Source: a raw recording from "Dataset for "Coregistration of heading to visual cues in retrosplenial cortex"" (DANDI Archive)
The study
The authors ask how posterior dysgranular retrosplenial cortex aligns the sense of heading with visual landmarks. Awake head-fixed mice sit in a round, air-floated chamber with visual cues on its wall, while calcium activity is imaged by two-photon microscopy through a cranial window.

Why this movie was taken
It is one of many recordings, in local excitatory neurons or incoming axons, under different ways of changing heading. Here a motor turns wall and floor around female mouse SKKS091 (TITL-GCaMP6s; Slc17a7-Cre). Excitatory neurons express GCaMP6s, which brightens when calcium rises from firing. One grey fluorescence panel, 1.36 µm per pixel (about 650 µm across). The clip covers 0 to 59.6 s of the first rotation block, lit according to the protocol, not the whole recording. Heading starts at 184 degrees; full turns end at 19.0, 37.9 and 56.5 s. Cue positions were not recorded. Each of 150 frames averages four raw frames (0.4 s), lightly smoothed, so fast events are blurred. Sideways motion was corrected; focus shifts and bleaching were not. Contrast is fixed; the picture may be rotated or mirrored. The clip was not chosen for its content.

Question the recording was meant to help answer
How, if at all, does the activity of these neurons relate to the mouse's heading relative to the chamber?

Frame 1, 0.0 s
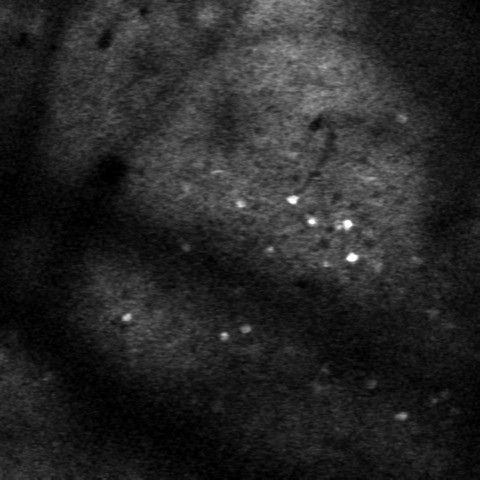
The excitatory neurons of posterior dysgranular retrosplenial cortex sit where visual input meets head-direction signals; other work places heading-tuned cells here, with inputs from visual cortex and anterior thalamus. When one of these cells fires, calcium enters its soma and GCaMP6s brightens, then fades over a second or more, so the signal trails the spikes. Because the head is fixed while a motor turns the chamber, the inner ear senses no turn, and the cues sweeping past the eyes are the main evidence of changing heading, though floor movement under the paws may contribute. A cell tied to heading should brighten at the same part of each roughly 19-second turn; one driven by arousal or movement need not.

At the start, activity appears sparse. About ten cell bodies, roughly 10 to 15 µm wide, stand out, the brightest five or so clustered in one patch of cortex, while most neurons are lost in the diffuse glow of labelled dendrites and axons, or show as small dark spots. Blood vessels absorb light and leave dark bands and a thin branching shadow, so dimness there does not mean silence. One frame cannot separate firing from high resting GCaMP; the bright cells must change before they can be called active.

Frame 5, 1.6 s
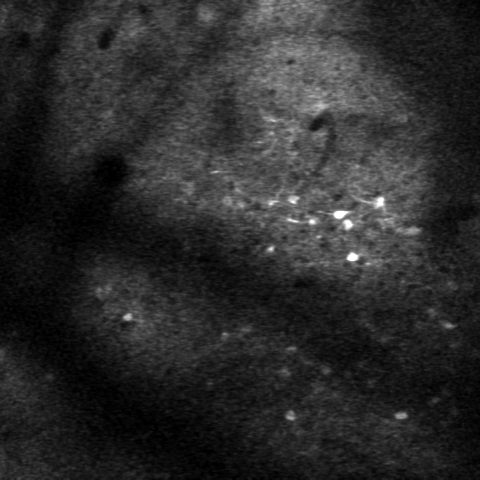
A new set of excitatory neurons lights up within the first 1.6 s of turning, roughly 30 degrees of heading change at the average speed, while some of the earlier bright ones fade. In the clustered patch, one soma climbs steadily from 0.4 s and another brightens from about 0.8 s together with the thin process running from it, probably a dendrite. This fits spikes opening calcium channels in soma and dendrites, with slow GCaMP6s summing a burst. The fading neighbours could be clearing calcium after earlier firing.

A shift in focal depth explains this less well: the dark capillary and the fine grain of the tissue stay as they were, although a few processes appear and one soma dims as a process comes into view beside it. The diffuse glow of dendrites and axons brightens by several percent at the same time, so many cells probably receive extra drive together. Two bright somata in the patch barely change, but they sit near the top of the display range, so their steadiness leaves open continued firing or high resting signal. Start-of-rotation arousal could recruit cells together, so heading tuning must wait for a repeat on the next turn.

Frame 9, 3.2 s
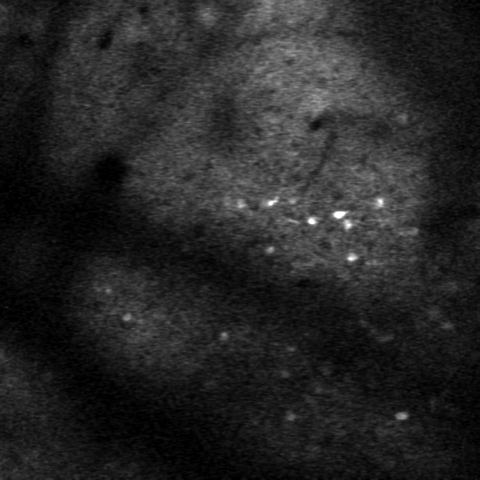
Activity passes to a different subset of the clustered excitatory neurons as the chamber turns roughly another 30 degrees. One soma at the cluster's edge and its short process brighten until about 2.4 s and stay bright. A second soma nearer the middle rises sharply between 2.0 and 2.4 s, and a fainter neighbour peaks near 2.8 s. Meanwhile the cell with the long dendrite holds until 2.4 s, then dims together with that dendrite, and several other somata fade over about a second. That pace fits pumps clearing calcium after a burst while other cells begin firing, and staggered peaks are what cells with different preferred headings would give.

A shared drive is also at work: the diffuse glow of dendrites and axons peaks near 2.0 to 2.4 s and falls by about a tenth by 3.2 s, as the fine processes disappear. The capillary and the grain of the tissue stay the same, so this is a wave of activity more than a change of depth. Neighbours changing in opposite directions show that the shared wave does not explain everything. The brightest central soma stays at the top of the display range, so its heading dependence remains unknown.

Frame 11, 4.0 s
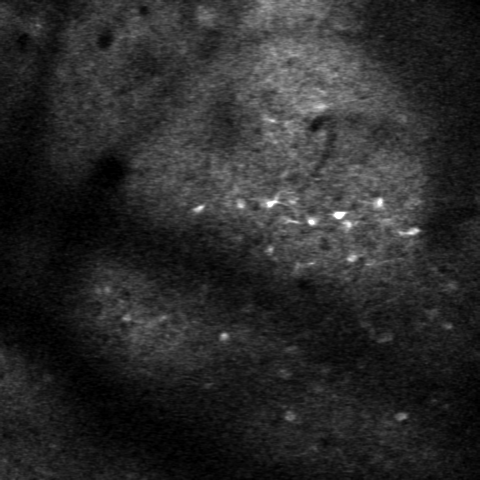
Two excitatory neurons at opposite ends of the cluster brighten together while the chamber turns about 15 degrees. One soma, absent at 3.2 s, is faint at 3.6 s and bright by 4.0 s. The other rises along with a strip of signal beside it, a process or part of a second cell, and a separate soma across the dark vascular band also gains signal. A rise over 0.4 to 0.8 s fits bursts of spikes loading soma and dendrite with calcium. One soma on the cluster's far side meanwhile dims, as if clearing calcium.

This looks like a second shared wave of drive, about two seconds after the first. Around ten bright somata rise and only about two fall, the diffuse glow of dendrites and axons climbs by about a tenth, and thin processes appear around several cells at once. The capillary remains at least as clear as before, so a depth shift is not needed. The brightest central soma again stays at the top of the display range. Shared arousal or a movement by the mouse could recruit cells this way, so heading tuning remains untested.

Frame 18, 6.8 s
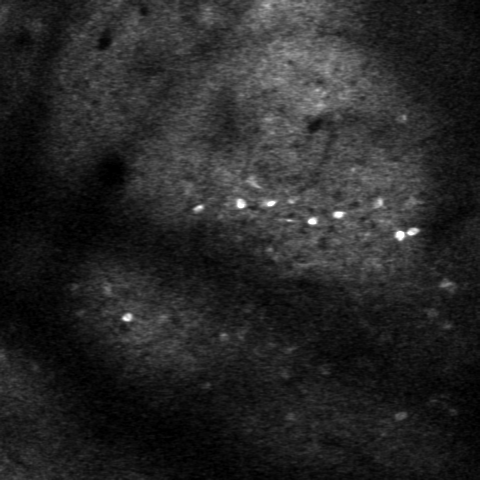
Three excitatory neurons become strongly active during roughly 55 degrees of turning. At the cluster's far edge, a second soma emerges from the strip beside the bright one by 4.8 s and is round and intense by 6.0 s. Another soma at the opposite end brightens between 4.8 and 5.2 s, and one across the vascular band rises between 5.6 and 6.0 s. All three stay bright to 6.8 s, as expected if continued spiking keeps replenishing calcium. Meanwhile two somata in the cluster's lower part fade over one to two seconds, consistent with calcium clearance.

The imaged plane steps to a slightly different depth between 5.6 and 6.0 s and does not step back by 6.8 s: the capillary loses contrast, several processes vanish, and the grain of the tissue changes. The first two cells rise before the step and stay bright after it, which favours real firing. The third rises with the step, so its timing is less secure, although the same soma was already visible from 0 to 2.4 s. Headings seen before and after this step are no longer sampled at the same depth. Whether heading drives these cells needs the next turn.

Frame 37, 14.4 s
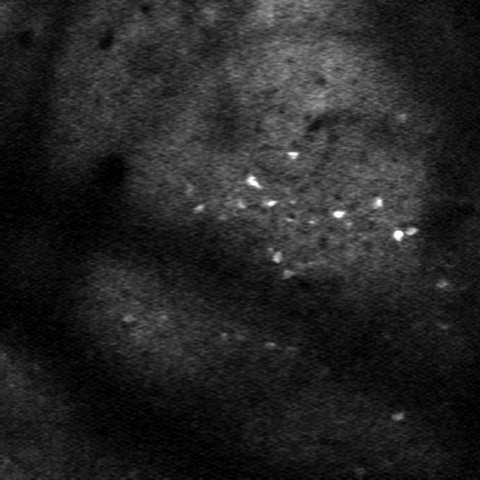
Different excitatory neurons take over as the chamber turns about another 145 degrees, reaching roughly three-quarters of the first turn. One soma above the cluster, invisible at 6.8 s, is bright by 8.0 s. A central cluster neuron and the cell across the vascular band fade over the next two to three seconds, as calcium is cleared once firing slows. Later, a soma with a tapering process, probably its dendrite, faintly visible before, brightens from about 11.2 s and is intense by 13.2 s, as another at the cluster's far side strengthens and a cell near the vascular band appears.

The tissue grain and the capillary stay the same from 7 to 14.4 s, so the imaged plane holds still, and firing explains these changes better than focus. Two somata toward the cluster's near end dim and then brighten again within this steady plane; one regains its full brightness in 0.4 s at 11.6 s, as a fresh burst would. Staggered activity fits different preferred headings, but some cells stay bright throughout, and no heading has yet repeated.

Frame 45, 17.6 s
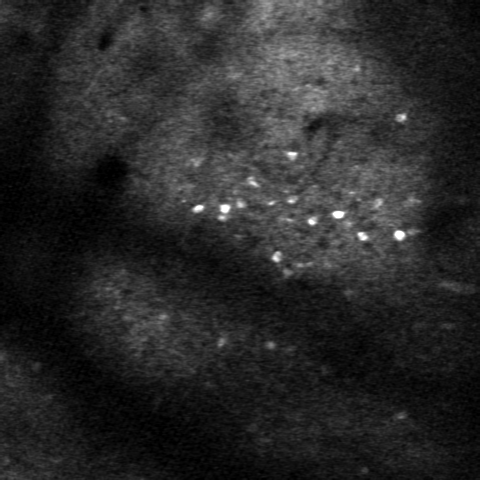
Activity is handed to a new group of excitatory neurons as the chamber turns about another 60 degrees, leaving roughly 27 degrees of the first turn. The neuron with the tapering dendrite, which became intense near 13.2 s, fades gradually along with that dendrite, and two other cluster somata also dim, consistent with firing slowing and calcium being cleared. A neighbour brightens by 14.8 s, holds to about 16.4 s and is dim by 17.2 s, a brief episode such as a narrowly tuned cell could give. A soma near the capillary's far end rises sharply by 15.2 s. Then several cluster neurons brighten between 16.4 and 17.6 s, two of them sharply in the last 0.4 s.

Two long-bright somata dip together around 15.6 to 16.0 s as the diffuse glow also falls, and the imaged plane does not change, so this is probably a brief shared lull. The late risers come with the opposite: the glow climbs by more than a tenth and fine processes appear beyond the cluster. Shared arousal or movement may therefore have recruited them together, although other neighbours continue to fade one by one. The approaching repeat of the starting heading is the first test.

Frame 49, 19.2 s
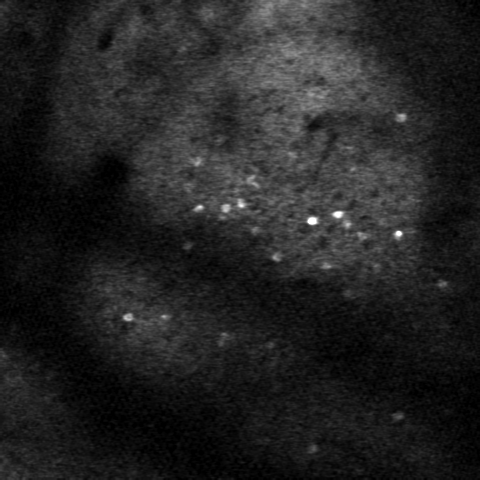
As the first turn closes at 19.0 s, most of the recently active excitatory neurons quieten together while one central cluster neuron keeps firing. That soma climbs from 17.2 to 18.0 s, then holds its brightness to 19.2 s as nearly all its neighbours dim, which favours sustained spiking. A soma beside the cluster's near end also brightens by 18.0 s, then slips back. Its two neighbours, the lower cell and one toward the far edge fade over about a second, and the diffuse glow of dendrites and axons falls by nearly a fifth from its peak at 18.0 s. The imaged plane does not change, so the end of a shared surge of drive, with calcium being cleared, fits better than depth.

Across the vascular band, a soma appears within 0.4 s, peaks near 18.4 s and fades. The neuron above the cluster loses over a third of its signal at 18.0 s while the glow is still rising, then keeps fading for over a second. GCaMP6s signals in transgenic mice can halve in about half a second (PMC4177405), so an abrupt end to its firing is enough. The starting heading has only just returned, and it was first seen at a slightly different depth, so tuning remains undecided.

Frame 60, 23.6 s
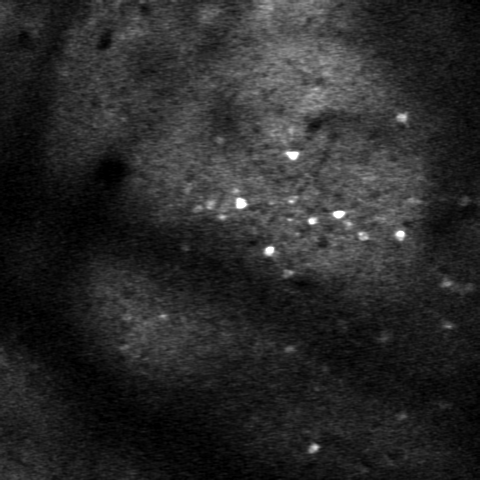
A few excitatory neurons are recruited, and others quieten, over the first 85 degrees or so of the second turn. A tapered, probably pyramidal soma beside the capillary, barely visible at 19.2 s, rises from 19.6 s, is intense by 20.8 s and stays so to 23.6 s. It is the neuron above the cluster that lit up near 8.0 s, since it lies in the same spot with the same shape in an unchanged plane. A soma near the vascular band also fires, appearing between 21.6 and 22.0 s and strengthening afterwards. The central neuron active at 19.2 s dims slightly by 20.8 s, and a soma across the band fades.

By 23.6 s several cells brighten together, including one at the far edge that had been dimming, and the diffuse glow rises by about a tenth. About a dozen bright somata rise and none falls, while the plane stays put, so a shared drive such as arousal or movement is the likely cause. The matching headings of the first turn, about 1 to 4.6 s, were seen mostly at a different depth, so the tapered cell's absence then is not a fair test of its tuning.

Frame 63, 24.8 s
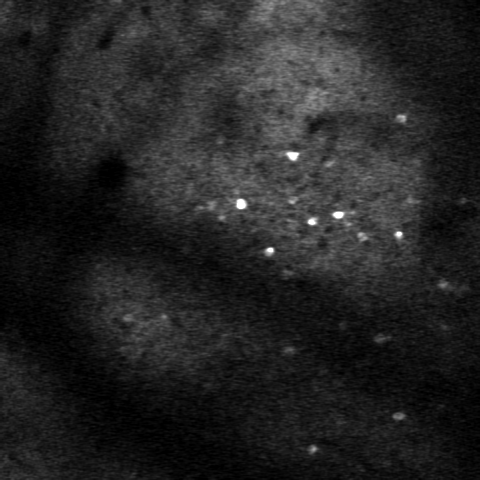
The shared surge that peaked near 23.6 to 24.0 s dies away over roughly another 23 degrees of turning, leaving a few excitatory neurons that keep firing. The tapered soma beside the capillary and the brightest soma at the cluster's near end stay intense. The tapered cell has now held for about 4 s, or some 75 degrees, so continued spiking probably keeps replenishing its calcium, and any heading tuning would be broad. The lower cell and the far-edge cell slip back a little, and a small central soma peaks at 24.0 s and fades within about a second, a pace that fits calcium clearance after firing slows.

Across the vascular band, one soma gains signal as another weakens. The diffuse glow falls by more than a tenth between 24.0 and 24.8 s while the capillary and the tissue grain stay the same, so a common drop in drive explains the joint fading better than depth does. The cells that stay bright and the one that rises show that the shared signal is not the whole story, but that does not establish heading tuning.

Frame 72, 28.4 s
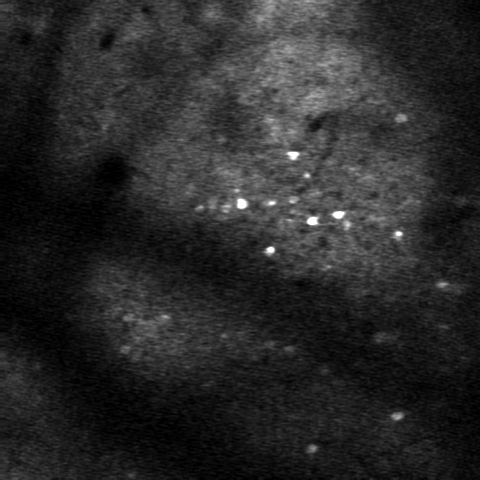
Most of the bright excitatory neurons stay active through roughly another 70 degrees of turning, to about the middle of the second turn, and a few cells join late. The tapered soma beside the capillary has now been intense for over 7 s, or about 145 degrees. Continued spiking best explains this, and it weakens the case for narrow heading tuning in this cell. Its timing also differs between turns: it is intense at about 25.4 to 26.2 s, yet it was almost dark at the same headings and in the same plane on the first turn, near 6.4 to 7.2 s.

Toward the cluster's far side, one soma fades over 1 to 2 s while a neighbour emerges by 26.0 s and persists, as calcium clearance in one and new firing in the other would give. A small soma then appears near the capillary's lower end by 28.0 s, and two central neurons brighten sharply by 28.4 s. The diffuse glow rises with this late group while the plane stays steady, so it resembles the surge of 23.6 s. Shared arousal is therefore the simpler explanation, and heading would need the same cells to respond on both turns.

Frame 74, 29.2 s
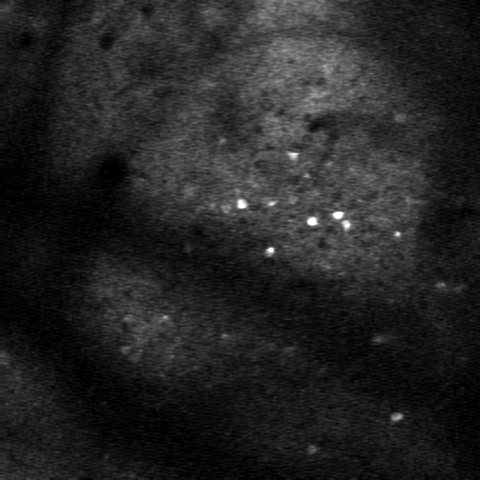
The tapered excitatory neuron beside the capillary dims after its long active episode, while a central neighbour is recruited over about 15 degrees of turning. The tapered soma falls stepwise from 28.4 s, and the small soma near the capillary's lower end fades with it. The plane does not change, which fits slower firing and calcium being cleared. Having stayed bright for about 145 degrees, the tapered cell remains a poor candidate for narrow heading tuning.

Beside the two brightest central neurons, which barely change, a soma rises clearly by 28.8 s and holds, as new spiking would produce. A far-side soma and one beyond the cluster dim as the diffuse glow falls by about a tenth, the way the surges near 18 and 24 s ended. A shared fall in drive therefore explains much of the fading, but not the neighbour that rises against it, which must have its own input.

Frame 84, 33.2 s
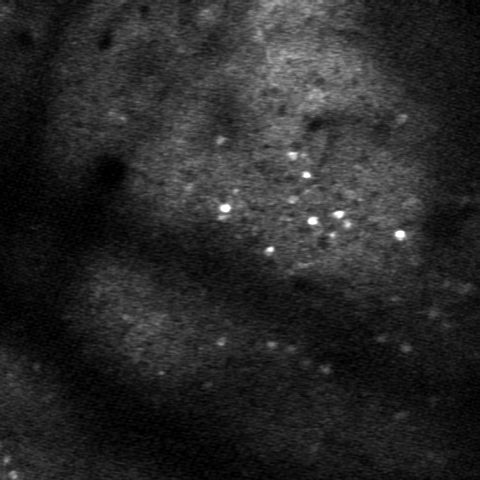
Excitatory neurons at opposite ends of the cluster take over as the chamber turns about 76 degrees. At one end, a bright soma fades from about 30.0 s and is lost by 32.0 s, when a neighbour about 20 µm away emerges; it is intense by 33.2 s. At the other end, an isolated soma strengthens from 30.8 s. Clearance of calcium in one cell and new bursts in others would fit, since both rises begin in a steady plane. Fine processes appear by 33.2 s, however, so depth may add to the last step.

The tapered soma beside the capillary and the small soma near its lower end keep dimming to about 29.6 or 30.0 s, then rebrighten by 30.4 s, and the small one holds.

Matching first-turn headings fall at about 10.2 to 14.2 s, in the same plane, and the cells do not repeat. The emerging neighbour and the small soma by the capillary were dark then, while the isolated soma was bright throughout. Across the cells sampled on both turns, activity at matched headings is no more alike than at other offsets, though with only about eight seconds of overlap weak tuning could be missed.

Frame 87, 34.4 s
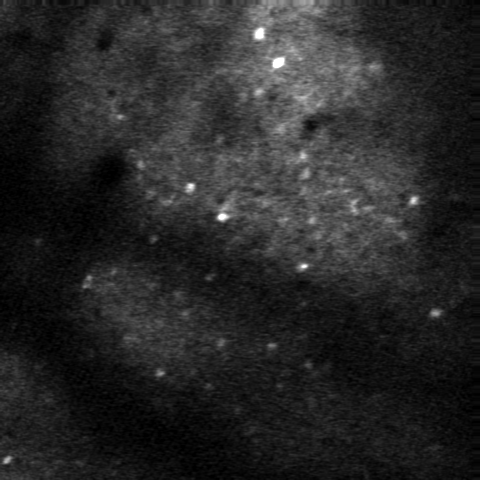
The imaged plane most likely moves abruptly through the cortex here, swapping one set of excitatory neurons for another, so little of this change can be read as firing. Between 34.0 and 34.4 s most bright cluster somata nearly vanish, including the long-steady central one and the isolated far-edge one. GCaMP6s rarely clears calcium that fast, let alone in many cells at once. Thin processes, probably dendrites, show where somata had been, while two intense somata appear beyond the cluster. One was only a slanted streak at 34.0 s, as if the plane passed from its dendrite into its body. The motion-correction margin also widens by several micrometres, so the brain probably shifted as the mouse moved.

The shift is already under way by 33.6 s, when the tissue grain starts to change and central cells dim. At 34.0 s the tapered soma beside the capillary gives way to a neighbour about 14 µm off, a swap that depth can produce. The soma beside the bright near-end cell rises sharply at 33.6 s too, so its new spiking is possible but not secure. The diffuse glow also rises to 34.0 s, so arousal or movement may drive cells while it moves the tissue. The roughly 23 degrees of turning here cannot test heading tuning until the former plane returns.

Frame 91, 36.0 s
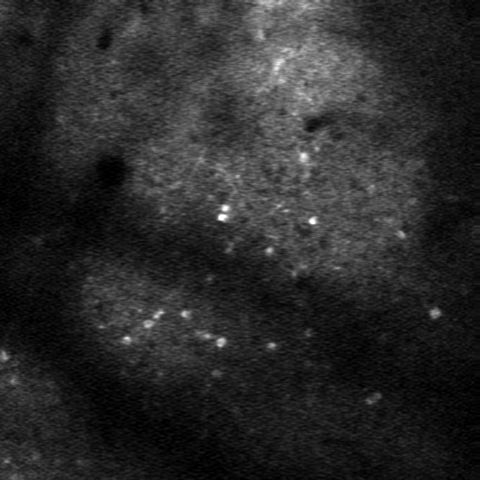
The imaged plane drifts partway back, but not to the plane of the first 33 s, so focus still governs much of which excitatory neurons appear over these roughly 30 degrees of turning. The two intense somata beyond the cluster fade progressively from 34.8 s and are gone by 36.0 s. Calcium clearance could match that pace, but one leaves a slanted streak like the one at 34.0 s, as if the plane passes from soma back into dendrite, and the motion-correction margin narrows too. Two other somata in and beside the cluster disappear by 35.6 s.

A soma emerges from about 35.2 s beside a bright one that stays nearly steady, and a more isolated soma, in the place of the earlier central one, strengthens from 35.2 to 35.6 s, then holds. New spiking may contribute, though returning focus is enough to explain both. Across the vascular band, several small somata or dendrite pieces are clear by 35.6 to 36.0 s, which suits a depth change or shared drive; the diffuse glow also brightens.

The same headings on the first turn (about 15.5 to 17 s) brought no such displacement, so the movement is not tied to that heading alone. Cells seen here cannot be compared fairly with that turn, because the plane differs.

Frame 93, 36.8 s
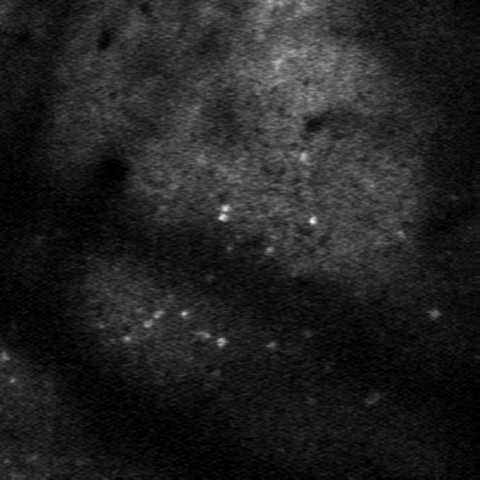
No new excitatory neuron is clearly recruited over roughly 15 degrees of turning; most visible cells lose signal together. The soma near the capillary, the far-edge one and several across the vascular band dim in steps over 0.8 s, while the close pair and the isolated soma fade more modestly. The diffuse glow of dendrites and axons falls by about a sixth at the same time, and the grain of the tissue does not change, so a shared fall in firing with calcium being cleared fits better than depth drift. The small bodies that appeared across the band at 36.0 s persist but dim, as the end of a brief shared drive would leave them.

On the first turn, the matching headings (about 17.0 to 17.9 s) included several cluster neurons brightening. Here the population is quietening instead, but the plane is clearly different, so the comparison says little about heading tuning.

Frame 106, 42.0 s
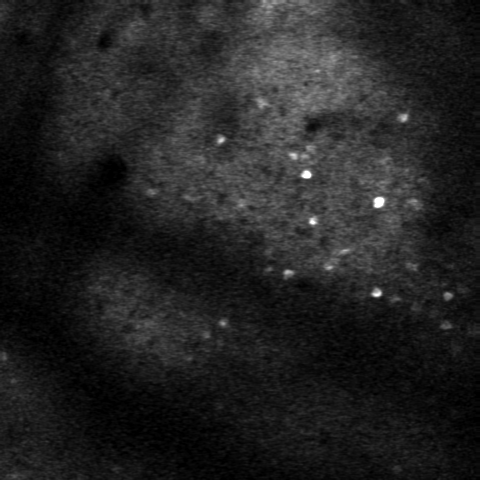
The visible population of excitatory neurons is almost completely replaced as the second turn ends at 37.9 s and the chamber turns about 100 degrees in all, probably through both a gradual depth shift and new firing. The close pair and the small bodies across the vascular band fade over about two seconds, slowly enough for calcium clearance. The diffuse glow reaches its lowest level between about 37.6 and 38.4 s. By 39.2 s, however, many faint somata have appeared together, as they would if the plane had moved.

Within the new plane, firing explains more. One soma in the cluster is faint at 38.4 s, intense by 38.8 s and then steady. A larger one, barely visible at 39.2 s, is bright at 39.6 s and the brightest by 40.0 s while that first soma holds. A soma by the vascular band rises between 40.0 and 41.2 s. The isolated soma dims, then rebrightens between 41.2 and 42.0 s among mostly steady neighbours, which suggests fresh spiking.

The first riser comes at nearly the same point in the turn as the tapered cell's rise at 19.6 to 20.8 s, but it lies about 30 µm from it, so this is not a repeat. It matches the position of the small soma near the capillary's lower end that fired from 30.4 s, and that soma was dark at this heading on the second turn.

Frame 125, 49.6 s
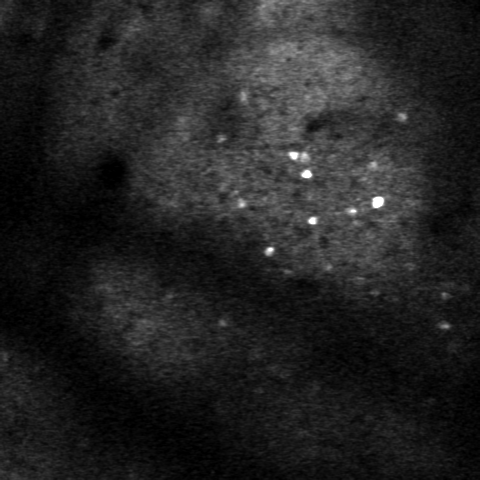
Within a steadier imaged plane, excitatory neurons are recruited one after another over about 147 degrees of turning. One central soma strengthens by 43.2 s. A cell beside the vascular band, faint from 43.2 s, climbs after 45.6 s and is already intense by 46.8 s. A small bright spot about 35 µm from the largest soma, a small cell or a stretch of its dendrite, appears at 46.0 s and strengthens by 48.4 s; then a faint close pair brightens, one member sharply, between 48.4 and 49.6 s. The tissue grain and two bright somata change little during these late rises, so new spiking explains them better than refocusing.

The largest soma stays intense from 39.6 s, about half a turn, probably through continued firing, though at the top of the display range its changes would be hidden. Several cells bordering the vascular band fade together over 3 to 5 s, slower than simple calcium clearance; their firing may taper, or the plane may tilt slightly. The diffuse glow no longer surges as it did before 37 s, so shared drive seems weaker now.

The sharp riser of the pair sits where the tapered soma was, and is probably that cell. It starts near 48.8 s, whereas at the matching heading on the second turn, about 30 s, it had already been bright for most of 10 s. The band-side cell also rises at a different heading from before (46.8 s, against 21.6 s). Neither shows a heading repeat.

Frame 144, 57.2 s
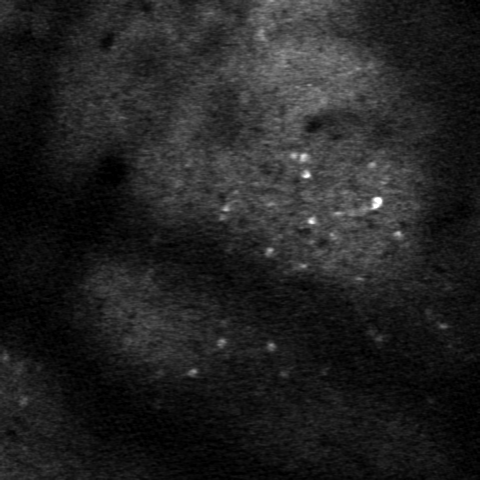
Firing among the excitatory neurons shifts through the end of the third turn, while a slow drift in depth probably reshapes the population. The fainter member of the close pair becomes intense by 50.8 s, and a cell farther along the cluster brightens with a short process. Both fade by 54.8 s, as expected if bursts end and calcium is cleared. The soma below the pair dims from 52.0 s, then recovers abruptly at 56.4 s, while the central near-end cell dims and rebrightens out of step with it, which argues against one shared drive.

The largest soma stays bright, but appears smaller as a long process, probably its dendrite, emerges from it through the bright spot seen since 46.0 s. This favours drift, and the tissue grain does change slowly, most clearly between 54.8 and 55.6 s, although calcium entering the dendrite could also light it up.

Across the vascular band, somata appear between 54.8 and 57.2 s, near the heading of the group at 36.0 s. At least one lies in the same place as a member of that group, so a repeat is possible, but the other members are missing, and a shared surge or a depth change accompanies both occasions.

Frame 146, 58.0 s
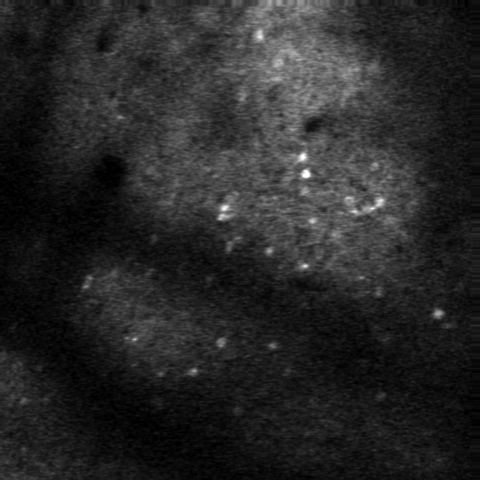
The imaged plane most likely jumps in depth again as the fourth turn begins, so the largest excitatory neuron's apparent loss of activity is mainly a change in which part of it is seen. Its soma stays intense to 57.6 s, then within 0.4 s only a small remnant and a beaded, curving process remain, too fast for GCaMP6s decay. That continuity supports the process being its dendrite, with a faint ring-like soma now beside it. Beyond the capillary, a fine branched process at 57.6 s gives way to a bright soma, and the motion-correction margin widens, so the brain probably moved.

The new plane resembles the one reached near 34.4 s: the grain of the tissue matches, the brain shifts sideways in the same direction, and some of the same somata reappear. One member of the close pair brightens by 57.6 s while the other fades, just as at 34.0 s, so this swap is probably depth rather than firing. A cell beside the vascular band and one across it rise before the jump and may be spiking, though drift had already begun.

The two jumps fall about 100 degrees apart in heading, so they look like the same kind of movement by the mouse occurring at different headings, not a response locked to one.

